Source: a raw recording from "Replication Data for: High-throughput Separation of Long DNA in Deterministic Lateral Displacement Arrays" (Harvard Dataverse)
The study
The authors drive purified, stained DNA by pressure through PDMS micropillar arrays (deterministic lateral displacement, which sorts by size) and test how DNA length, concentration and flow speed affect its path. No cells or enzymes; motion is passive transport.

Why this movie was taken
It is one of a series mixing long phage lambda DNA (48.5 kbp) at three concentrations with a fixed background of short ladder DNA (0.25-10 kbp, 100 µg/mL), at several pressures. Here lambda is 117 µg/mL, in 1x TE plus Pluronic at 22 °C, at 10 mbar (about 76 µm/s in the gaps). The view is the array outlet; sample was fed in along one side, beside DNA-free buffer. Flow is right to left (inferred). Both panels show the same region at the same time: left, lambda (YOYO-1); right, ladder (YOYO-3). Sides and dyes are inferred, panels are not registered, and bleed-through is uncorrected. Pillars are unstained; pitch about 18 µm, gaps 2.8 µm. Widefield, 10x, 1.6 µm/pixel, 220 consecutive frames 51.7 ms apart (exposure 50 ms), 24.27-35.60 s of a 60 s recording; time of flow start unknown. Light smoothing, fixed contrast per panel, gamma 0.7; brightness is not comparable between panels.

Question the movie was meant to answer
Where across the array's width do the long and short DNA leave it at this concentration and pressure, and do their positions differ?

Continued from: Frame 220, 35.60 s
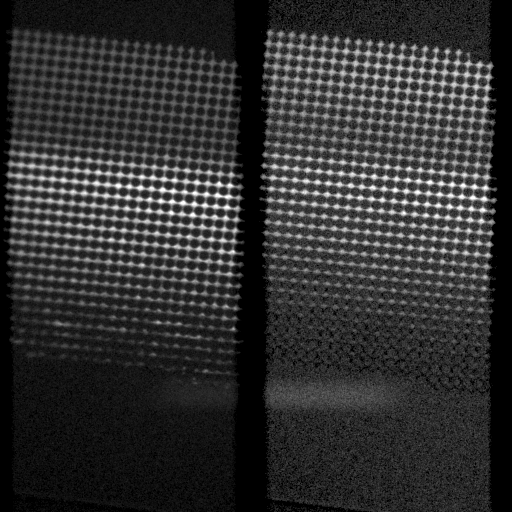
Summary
Pressure carries two DNA populations passively through tilted pillar rows. Molecules that behave as large are displaced along the rows, and smaller ones follow the mean flow. From the first frame (24.27 s) to the last (35.60 s), lambda forms a mid-width band with a sharp boundary facing the ladder-rich edge and a fading fringe on the other side. Ladder is strong at the edge, dips, and peaks again within lambda's band.

Bright fringe objects show the transport. They are probably lambda clusters, because each carries roughly 13-19% of the lambda signal of a whole dense-band pore, far more than one coil should. They creep compactly through pores (about 35 µm/s) and smear as they speed up through gaps (about 70 µm/s), repeating every 0.33-0.41 s (43-53 µm/s). Neighbours are often out of phase, so position among pillars sets the cycle, not pressure pulses. Paces differ lastingly between objects, and one quickened from 0.38 to about 0.29 s per pillar. From 28.2 s one object divided into two. At about 33-34 s a faster object caught a slower group in its row, forming a train of signal, and then drew ahead (to 35.60 s).

Five long tracks of 17-20 pitches show no hop. With a row shift of one in 50, a zigzag would give only about two, so this favours displacement modestly. Lambda's sharp boundary also follows the pillar rows across the view. By 33.43 s the initial DNA should nearly all have left, yet both profiles held.

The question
The movie answers this partly. Lambda's main band begins about a third of the way across from the ladder-rich edge and is brightest about two-fifths across. Its sparse fringe continues nearly to the opposite side. Ladder leaves from the edge through mid-width, so the positions differ but overlap. The frames at 24.27, 27.84, 30.53, 33.43 and 35.60 s all show this, and the profiles change by less than about 4%.

The size of the overlap is less certain. Bleed-through of lambda can account for only a small part of ladder's second peak: the ladder-to-lambda ratio of bright fringe objects ranges from about 6% to 25%, and even a bleed-through of 6-10% would supply at most about a sixth of the peak. YOYO redistributes between DNA molecules slowly (PMC3799460), so dye exchange is possible but not the obvious cause. Lambda's weak edge signal stays flat where ladder falls by about a third, so it is not simply ladder bleeding through; its source is unknown. In the same series the second peak is absent with 3.7 µg/mL lambda at 50 mbar and with 117 µg/mL at 1000 mbar, so it depends on conditions.

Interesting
1. Fringe objects are drawn out and compacted at every pillar. Their effective size may therefore change as they are displaced. I am confident of the cycle and moderately of true stretching, since streaks of 10-15 µm exceed the 4 µm blur. Compaction may be flow slowing rather than recoil. Test with stroboscopic, high-magnification imaging of dilute lambda at several pressures.

2. Lambda's band is sharp on one side only, and ladder peaks there after a dip. Crowded lambda might carry ladder along, or the longest ladder fragments, near the estimated 0.6 µm critical size, might be displaced themselves. The shape is clear; the cause is a guess. Test with each DNA alone, swapped dyes, single-length fragments and a lambda dilution series at this pressure.

3. The brightest, most displaced objects look like clusters, and some carry ladder dye. Entangled or end-joined lambda would be displaced most and could divide, as one object did. The train, by contrast, was separate bodies passing in one row. Confidence in clusters is moderate, because channel depth and staining evenness are unknown. Test by heating and rapid cooling to open the cohesive ends, then recounting bright objects against single-molecule brightness.

